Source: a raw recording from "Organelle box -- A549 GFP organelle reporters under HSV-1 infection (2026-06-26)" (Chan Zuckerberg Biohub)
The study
Live A549 human lung adenocarcinoma cells, each well carrying one GFP-tagged organelle marker, were left uninfected or given mCherry-tagged herpes simplex virus 1 (HSV-1) at MOI 3 and imaged on a spinning-disk confocal. This marker was filmed in 32 infected fields (wells B2, C2) and 9 uninfected fields (well A2).

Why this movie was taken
It is one infected field among many, collected to follow organelles during infection and not chosen for what it shows. Four panels of the same field: top left, GFP-tagged H2BC21 (chromatin), maximum projection that may not span the cells' whole depth; top right, label-free phase reconstructed from brightfield, one plane; bottom left, the virus's mCherry, which fills infected cells, one plane; bottom right, Hoechst (DNA), one plane. Seven frames, at 0, 3, 6, 9, 12, 15 and 18 h after virus was added; 0.352 µm per pixel. Fluorescence is shown with gamma 0.7 and fixed contrast; the brightest parts can saturate. Bleaching, drift and focus are uncorrected. Cells can move, divide or detach unseen between frames. Fields of one well may overlap and are not independent replicates.

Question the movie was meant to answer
Do chromatin, DNA stain, cell shape and viral mCherry signal change over 18 h after virus is added, and if so, when and in which cells?

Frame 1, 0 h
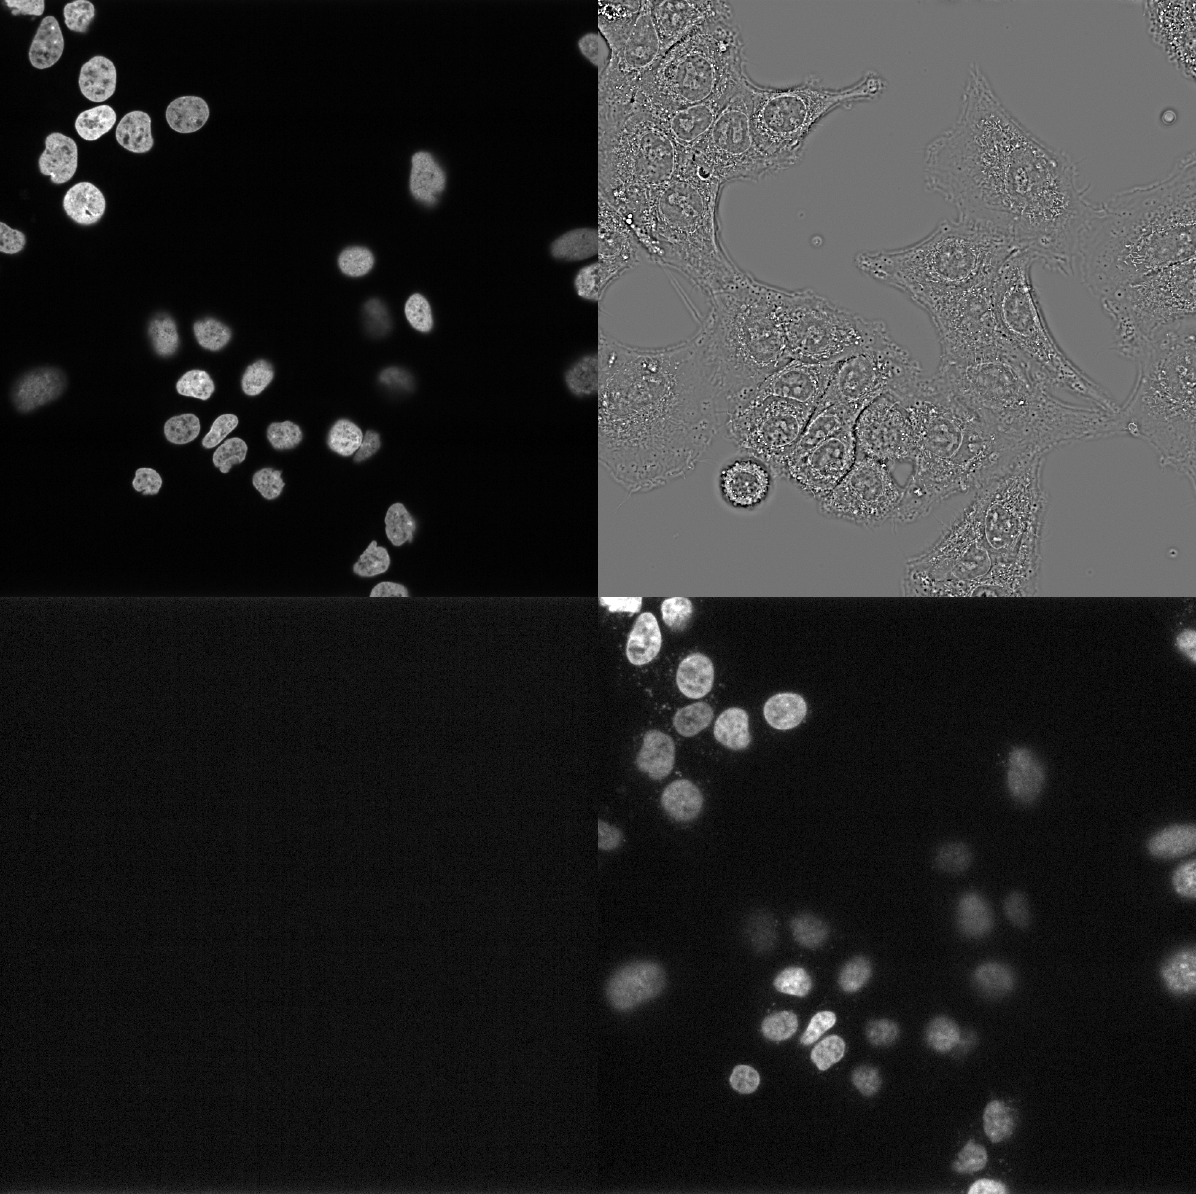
These A549 lung carcinoma cells are still in their pre-expression state: their nuclei look like interphase nuclei, and no cell shows viral mCherry above background. That does not mean virus is absent, because incoming particles carry no detectable reporter and a cell fills with mCherry only after viral DNA reaches the nucleus and its genes are transcribed and translated. H2BC21-GFP is built into nucleosomes, so it reports where host chromatin lies. It forms a fine mesh with darker holes, many of them probably nucleoli, which phase also shows inside the nuclei. Hoechst fills largely the same nuclei, as expected when most DNA is host chromatin. A few nuclei are faint in GFP, including one clearly stained by Hoechst, so tagged-histone level, or focus, varies from cell to cell.

The cells adhere in epithelial islands with spread, thin edges and granular cytoplasm. One cell is round and refractile, but its small nucleus shows no clear mitotic chromosomes, so it may be poorly attached or stressed.

HSV-1 is known to replicate in nuclear compartments that displace host chromatin toward the nuclear edge, and later to round cells up. At MOI 3, random entry predicts about 95% of cells infected, though probably not in synchrony. The test is whether chromatin and shape change with mCherry onset.

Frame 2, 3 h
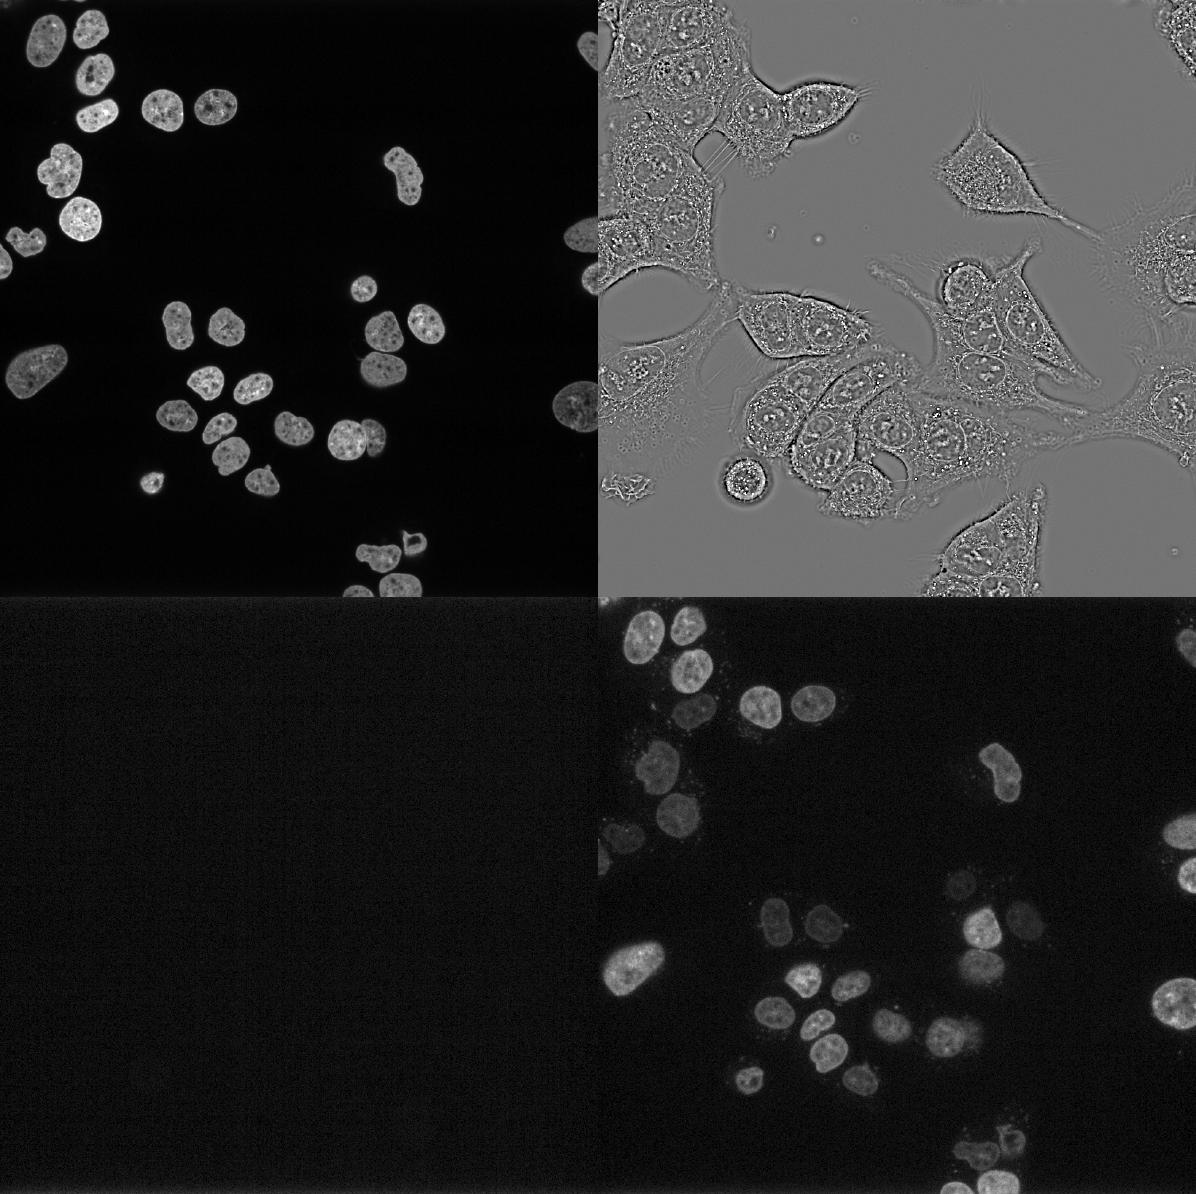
The cells are pulling in their edges while viral mCherry is barely starting. The isolated, broadly spread cell has contracted to a compact body with a trailing tail, fine fibres project from several margins, and gaps have opened between neighbours; the cells now cover roughly 51% of the field, down from 58%. The fibres are probably retraction fibres, left where adhesions hold while actomyosin draws the edge inward. Another infected field of this well retracts too, whereas two uninfected fields spread slightly (about 69% to 73–75%), so imaging stress alone is unlikely; virus entry signalling, early viral genes or something else in the inoculum could drive it. One cell in the central group has rounded over a smaller nucleus.

Most nuclei keep chromatin across their interior around dark holes, without general displacement to the rim. An exception near the lower edge is small and angular, with H2BC21-GFP and Hoechst both ringing an empty centre. Its cell and the already round cell carry mCherry just above noise, making a viral compartment likelier than a vacuole or dying nucleus. The round cell's nucleus has lost about 30% of its area, from early infection or stress.

Nuclei faint in GFP earlier now match their neighbours in sharper focus, so focus probably explained much of that difference, rather than low tagged histone.

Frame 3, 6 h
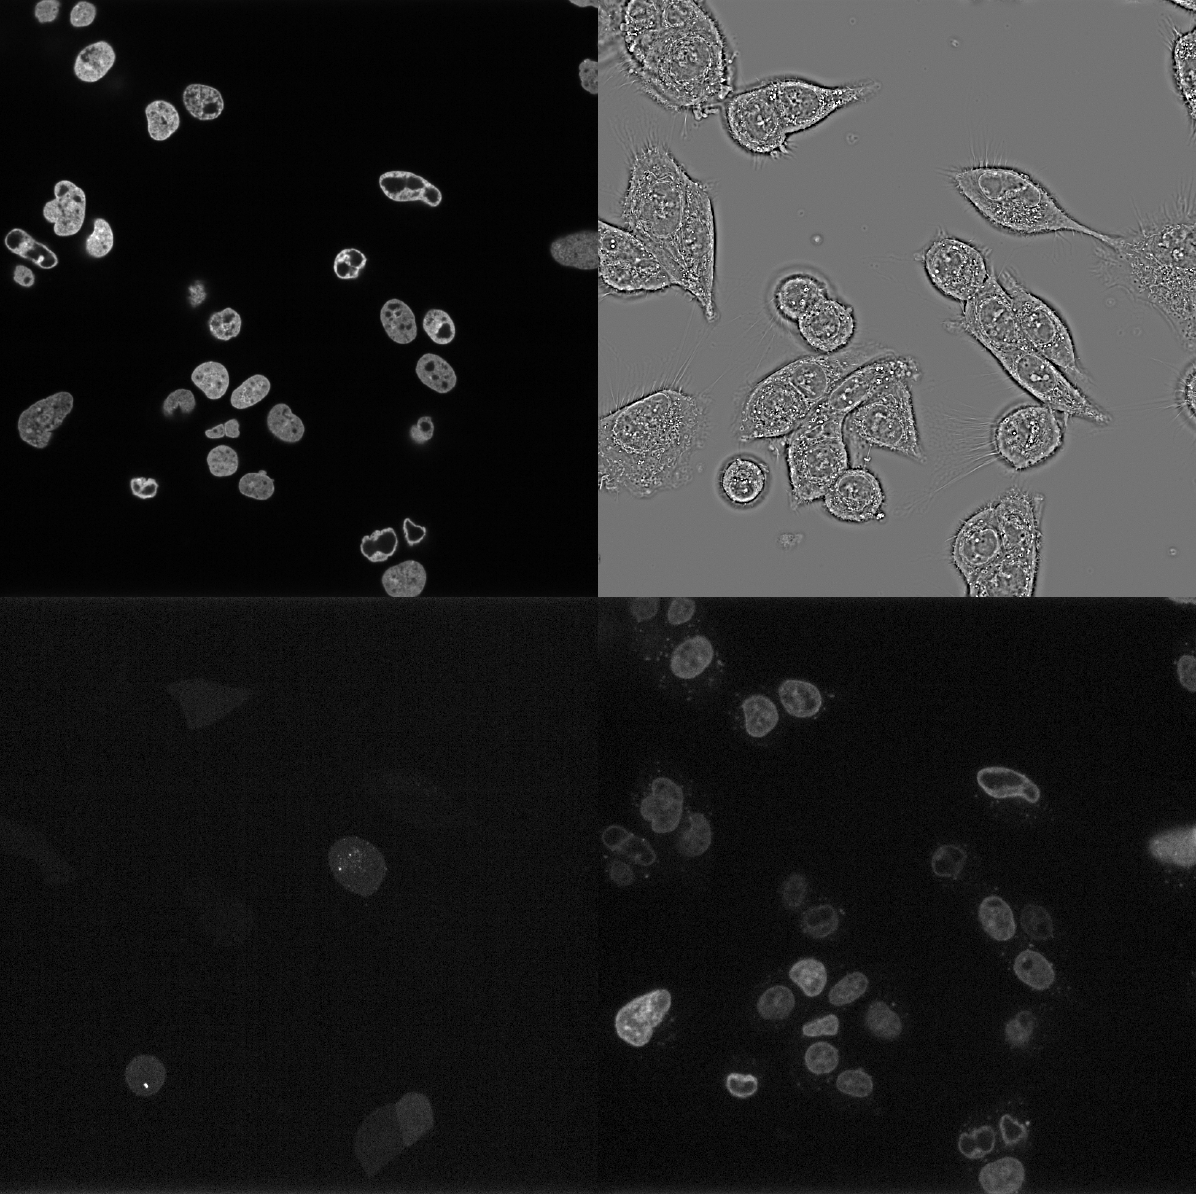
Infected cells have now entered viral gene expression, and their nuclei are being remodelled. Most of the clearest mCherry-positive cells, including the long-rounded cell, the rounded one at the top of the right-hand chain and two neighbours near the lower edge, have H2BC21-GFP squeezed into rims and strands around large cavities. Hoechst dims in many of the same cavities, so host chromatin has been displaced rather than merely losing its tag. These are probably viral replication compartments; viral DNA inside may be too dilute to stand out. The nucleus already ringed at 3 h lies in one of the brightest cells, favouring a viral compartment.

Onset is uneven, and the two readouts do not keep one order. The isolated tailed cell and a cell at the left edge have strongly hollowed nuclei with only faint mCherry, and a chain nucleus has an enlarged hole without clear reporter. Conversely, one cell of the upper pair is clearly mCherry-positive while chromatin still spans its nucleus, interrupted only by enlarged holes. Many other nuclei remain filled and reporter-negative.

Retraction continues, and some cells have rounded without visible mCherry, leaving long retraction fibres. Rounding alone therefore does not mark expression here.

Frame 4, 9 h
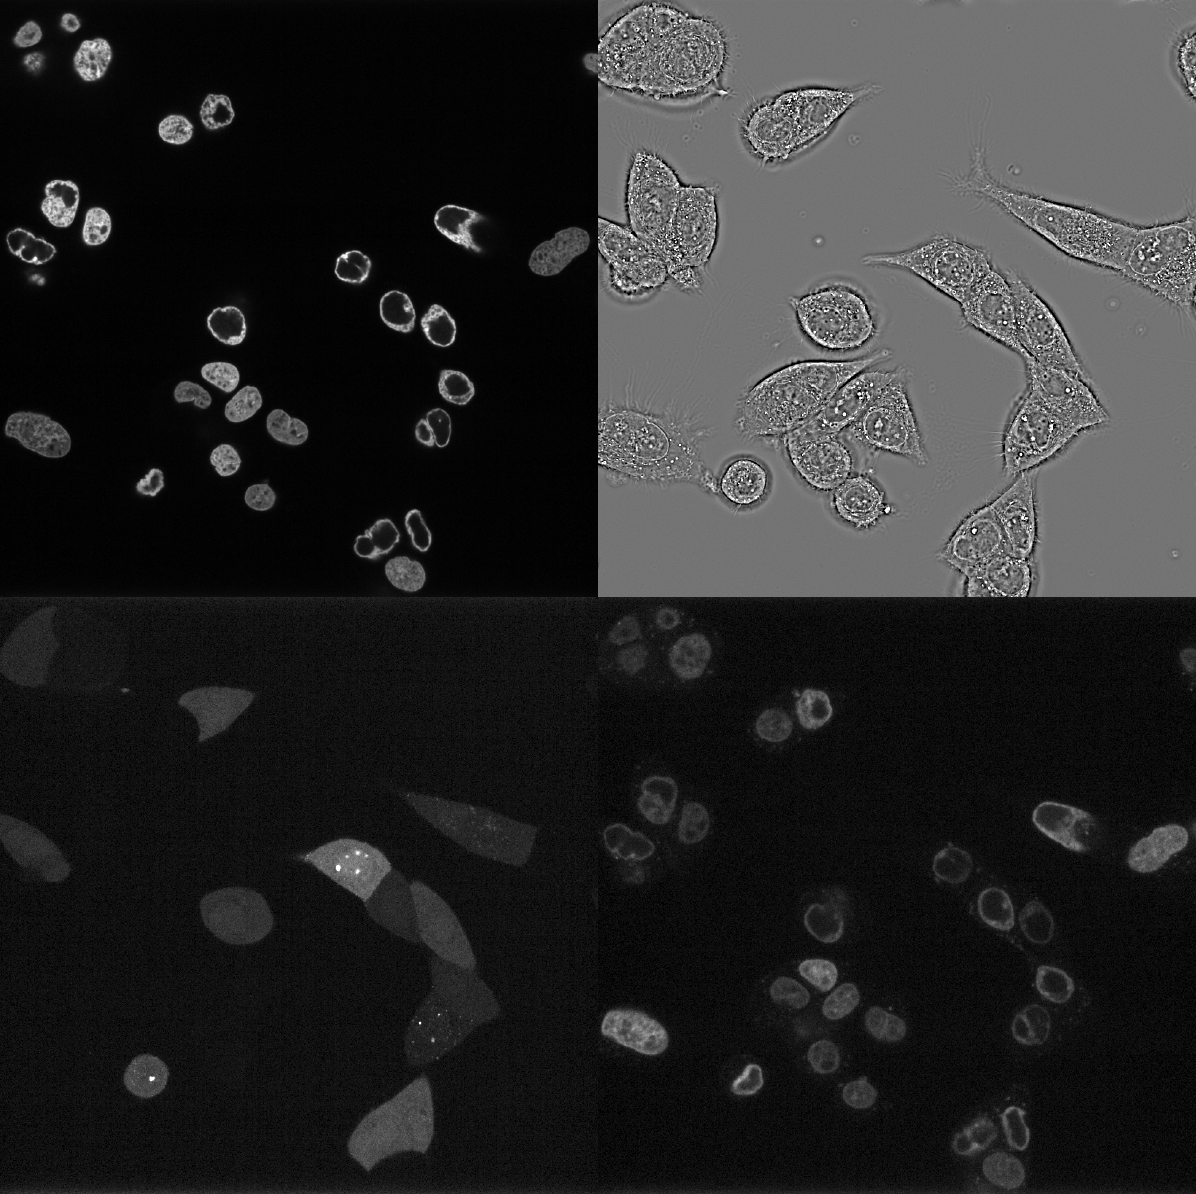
Infection has moved from a few scattered cells to a cohort, and host chromatin is being cleared from most of each affected nucleus. In the chain of cells on the right, three nuclei with separate holes at 6 h now have H2BC21-GFP and Hoechst confined to rims around one dominant cavity, and mCherry fills the chain. Small viral replication compartments have probably grown and merged, pressing host chromatin against the envelope; in Vero cells, compartment coalescence and chromatin displacement were seen to run concurrently (PMC6832731).

Reporter and hollowing again lack a fixed order. A large-lobed nucleus on the left has begun to hollow without mCherry, but in the top-left cluster newly mCherry-positive cells include nuclei still largely filled. The compact central island and two large spread cells keep chromatin throughout and no reporter, so they are delayed, restrictive or uninfected.

The isolated tailed cell, now clearly mCherry-positive, has shifted about 20 µm along its old tail to touch the right-hand spread cell, drawing out a long arm behind it. The chain's rounded mCherry-positive cell has re-spread with a long process, so its rounding was not terminal. The lower infected pair, unequal in mCherry at 6 h, now looks uniform; fusion or converging expression could explain that.

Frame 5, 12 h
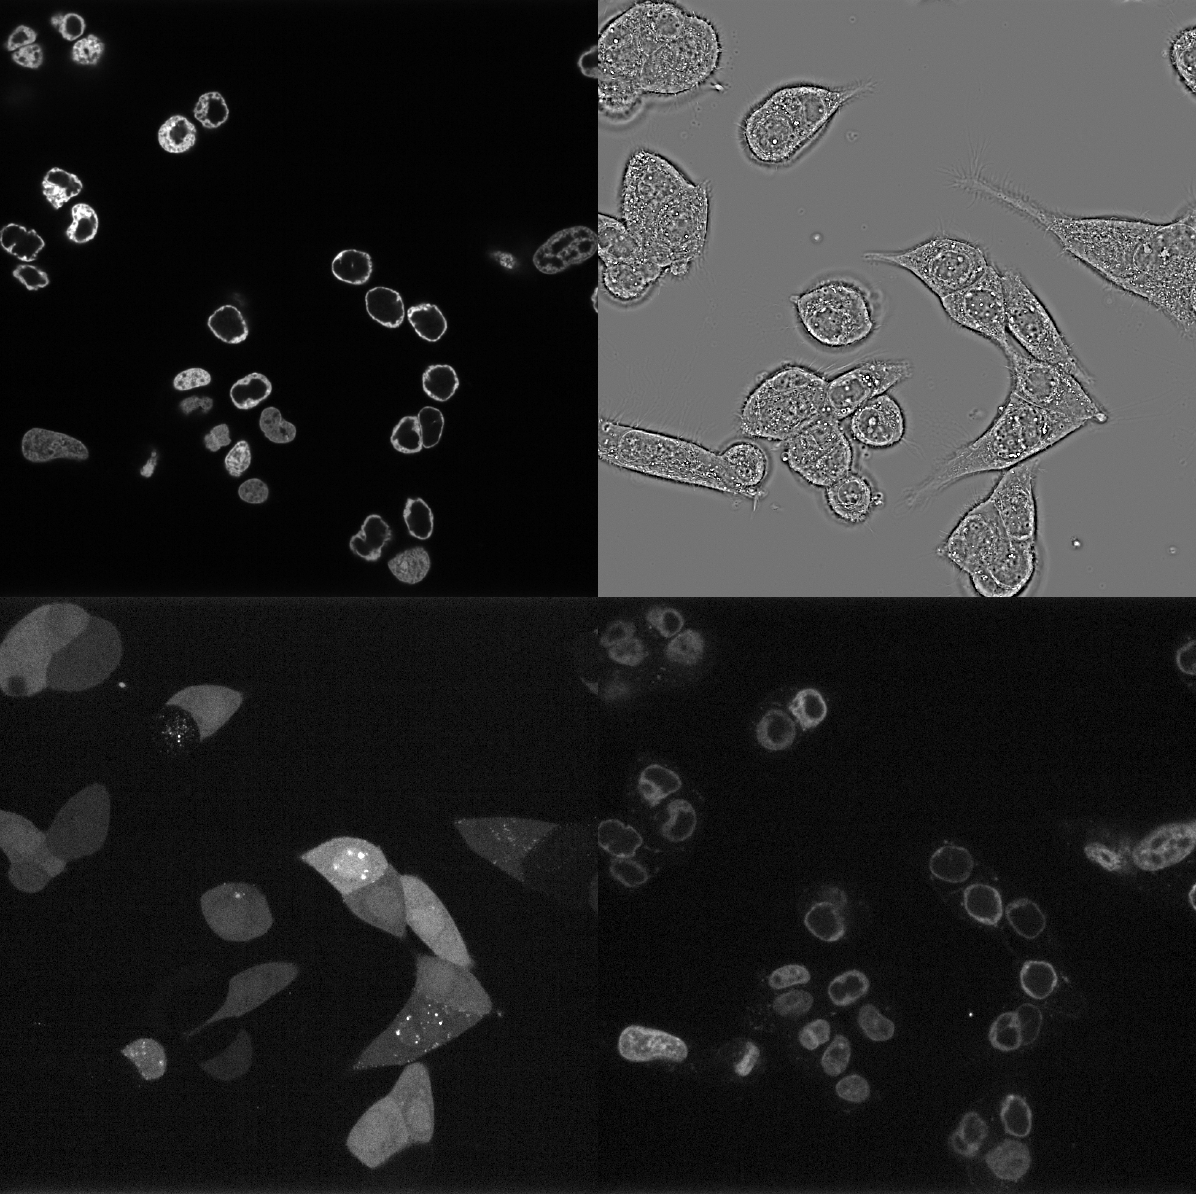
Infection has reached the delayed cells, while first-wave nuclei complete their reorganisation. In the right-hand chain, mCherry has brightened and H2BC21-GFP forms thin rims around rounder, single cavities, consistent with replication compartments still filling the nucleus. A second wave is starting: an elongated cell in the central island and a cell at the left have gained mCherry and ringed nuclei, and the large spread cell on the right now has big cavities with faint mCherry. Another island cell and part of the top-left cluster carry reporter over nuclei still mottled with chromatin, so clearing can lag expression. Late arrival could mean slow progression or spread from neighbours.

In the upper pair, one nucleus has opened a central hole although its cell shows mainly mCherry puncta, perhaps engulfed material. The lobed nucleus on the left has hollowed further without reporter.

The left spread cell has drawn out into a long band reaching the long-rounded cell, and presses on it. That cell's nucleus shows only as a sliver, and the tailed cell's as a small clump; either could be out of the imaged depth rather than collapsed. The lower pair now shows a clear boundary, weakening my fusion suggestion.

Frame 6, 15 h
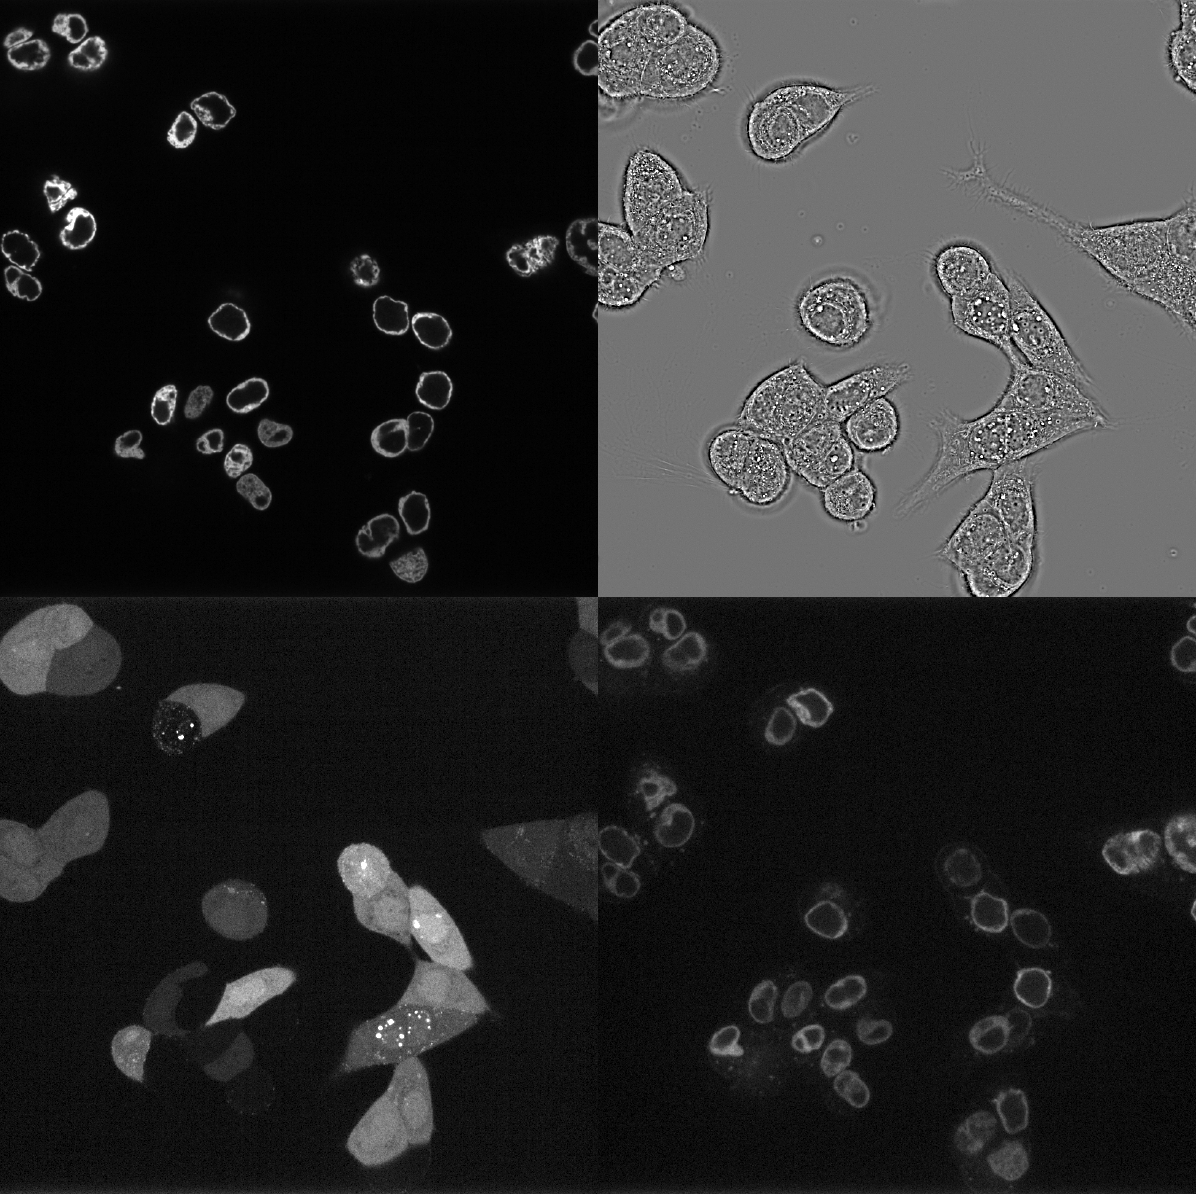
The second wave is now clearing host chromatin, while first-wave cells lose their shape. In the top-left cluster and central island, several nuclei that were mostly filled at 12 h now show H2BC21-GFP and Hoechst around cavities. The island's elongated cell has brightened about fivefold in mCherry, and faint reporter has appeared in neighbours, fitting continued onset from slow infection or spread. The large spread cell on the right has hollowed and become clearly mCherry-positive. A cell at the lower edge still keeps chromatin throughout without clear reporter.

At the top of the right-hand chain, the cell has withdrawn its process and rounded, and its nucleus has shrunk into a coarse ring, probably late cytopathic collapse. Brighter mCherry foci near chain nuclei may be aggregates or vesicles. The left spread cell has contracted against the long-rounded cell, leaving fibres; its nucleus is only Hoechst haze, probably out of focus.

The upper pair's puncta-rich cell now has a rimmed nucleus, so missing clear diffuse reporter does not prove absence of infection. The tailed cell's and long-rounded cell's nuclei appear at full size again, hollow and within mCherry-positive cells, so neither had collapsed.

